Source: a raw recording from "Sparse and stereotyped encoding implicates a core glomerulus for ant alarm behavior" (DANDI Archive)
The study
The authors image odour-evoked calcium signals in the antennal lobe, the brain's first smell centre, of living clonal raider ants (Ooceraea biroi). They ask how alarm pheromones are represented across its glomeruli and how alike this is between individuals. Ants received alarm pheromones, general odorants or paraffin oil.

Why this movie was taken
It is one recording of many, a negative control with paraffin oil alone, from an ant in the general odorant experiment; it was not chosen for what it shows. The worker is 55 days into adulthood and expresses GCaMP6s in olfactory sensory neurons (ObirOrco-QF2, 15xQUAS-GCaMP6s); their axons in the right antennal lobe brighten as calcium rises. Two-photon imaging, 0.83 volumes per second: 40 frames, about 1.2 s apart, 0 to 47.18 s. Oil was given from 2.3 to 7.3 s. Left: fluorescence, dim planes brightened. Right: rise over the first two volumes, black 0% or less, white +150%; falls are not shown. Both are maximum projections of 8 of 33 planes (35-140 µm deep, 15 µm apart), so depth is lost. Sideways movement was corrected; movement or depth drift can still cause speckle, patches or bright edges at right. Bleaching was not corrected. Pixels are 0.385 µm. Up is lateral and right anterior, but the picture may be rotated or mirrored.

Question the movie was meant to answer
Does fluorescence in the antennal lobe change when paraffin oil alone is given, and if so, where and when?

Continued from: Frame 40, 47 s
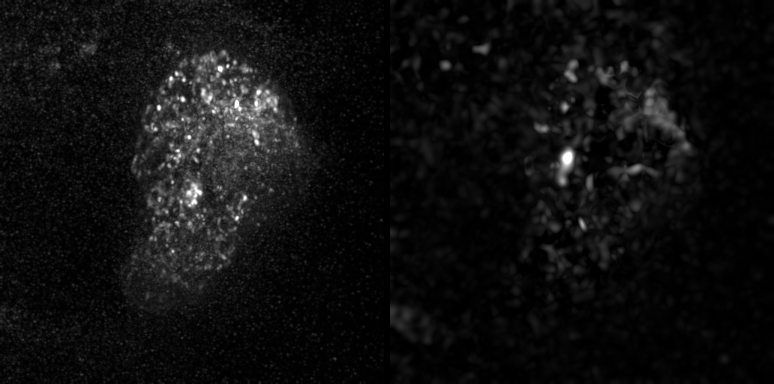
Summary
Olfactory sensory neurons carry odour signals from the antenna to the antennal lobe. Their firing raises calcium in their axon terminals, which GCaMP6s reports. In insects generally, axons sharing a receptor converge on one glomerulus. Here the labelled axons rested with uneven, punctate brightness at 0 s, then passed through the oil pulse (2.3-7.3 s) with weak, wandering rises and two small compact ones: a bead at 5 s and a rounded rise at 6-7 s. A thin curved streak appeared at about 7 s and became a hook by 12 s, while the strip beside it dimmed. The hook repeatedly broke up and returned, notably at 18, 33 and 38 s, while labelled structures elsewhere also changed, so the neuropil was probably shifting back and forth in depth. A compact spot lateral to the central cluster emerged at 19-21 s, reached the top of the rise scale at 28-29 s and persisted to 47 s, with a medial lobe that came and went. Spontaneous calcium or a displaced varicosity could explain the spot. A faint pair of rises at the posterior margin lasted from about 13 s to beyond 30 s. A fleck medial to the central cluster flickered from 27 s and stayed from 42 s. Patches on the anterior shoulder were strongest late and stayed uneven.

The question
The movie answers partly. Fluorescence did change, but I saw no broad or sustained glomerular rise during the oil pulse or soon after it. In another recording of this ant, 3-hexanone brightened much of the lobe by several hundred percent, from about 5 s to a peak near 15 s, so its axons could respond strongly. In that same window the oil recording shows the bead at 5 s (about 60%, one volume), the rounded rise at 6-7 s (about 50%), beads flashing at 8-12 s (about 125% at 11 s) and the hook. The bead returned at 21-24, 31, 34 and 36 s, the rounded rise at 17, 38, 40 and 44 s, and signals close to the flashing beads at 27, 30, 35-36 and 42-47 s, so none needs the oil. The hook's behaviour fits a moving border. The strongest lasting rise, the spot, began about 12 s after the oil ended, too late for a simple response. A weak response, a fall in calcium or activity in undisplayed planes could be missed, and one ant cannot show that oil is always ineffective.

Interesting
1. The spot and its medial lobe changed independently: the lobe dimmed at 33 and 45 s while the spot's unsaturated fluorescence held or rose. The lobe instead brightened with lobe-wide changes at 31 and 44 s, so it probably moved into a sampled plane, whereas the spot followed them much less. Confidence is moderate that they are separate, low for the spot's cause. Faster imaging with a calcium-insensitive red marker, before and after silencing the antenna, would test this.

2. The neuropil apparently returned to similar positions within one or a few volumes (hook at 36-38 s). Body movement, gut contractions or haemolymph pumping could displace the brain. Confidence is moderate for movement and low for its cause. Filming the ant while imaging a structural marker could link shifts to behaviour.

3. Labelled processes curved like outlines in the narrow medial end (0 and 18 s). They may be axons running around glomeruli; in honeybees, axon branches traced from one type of sensillum stayed mainly in the outer regions of glomeruli [PMC4148592]. Confidence is low, because projection mixes depths. High-resolution stacks of fixed brains, co-stained for GFP and a synaptic protein, would show where these axons lie.

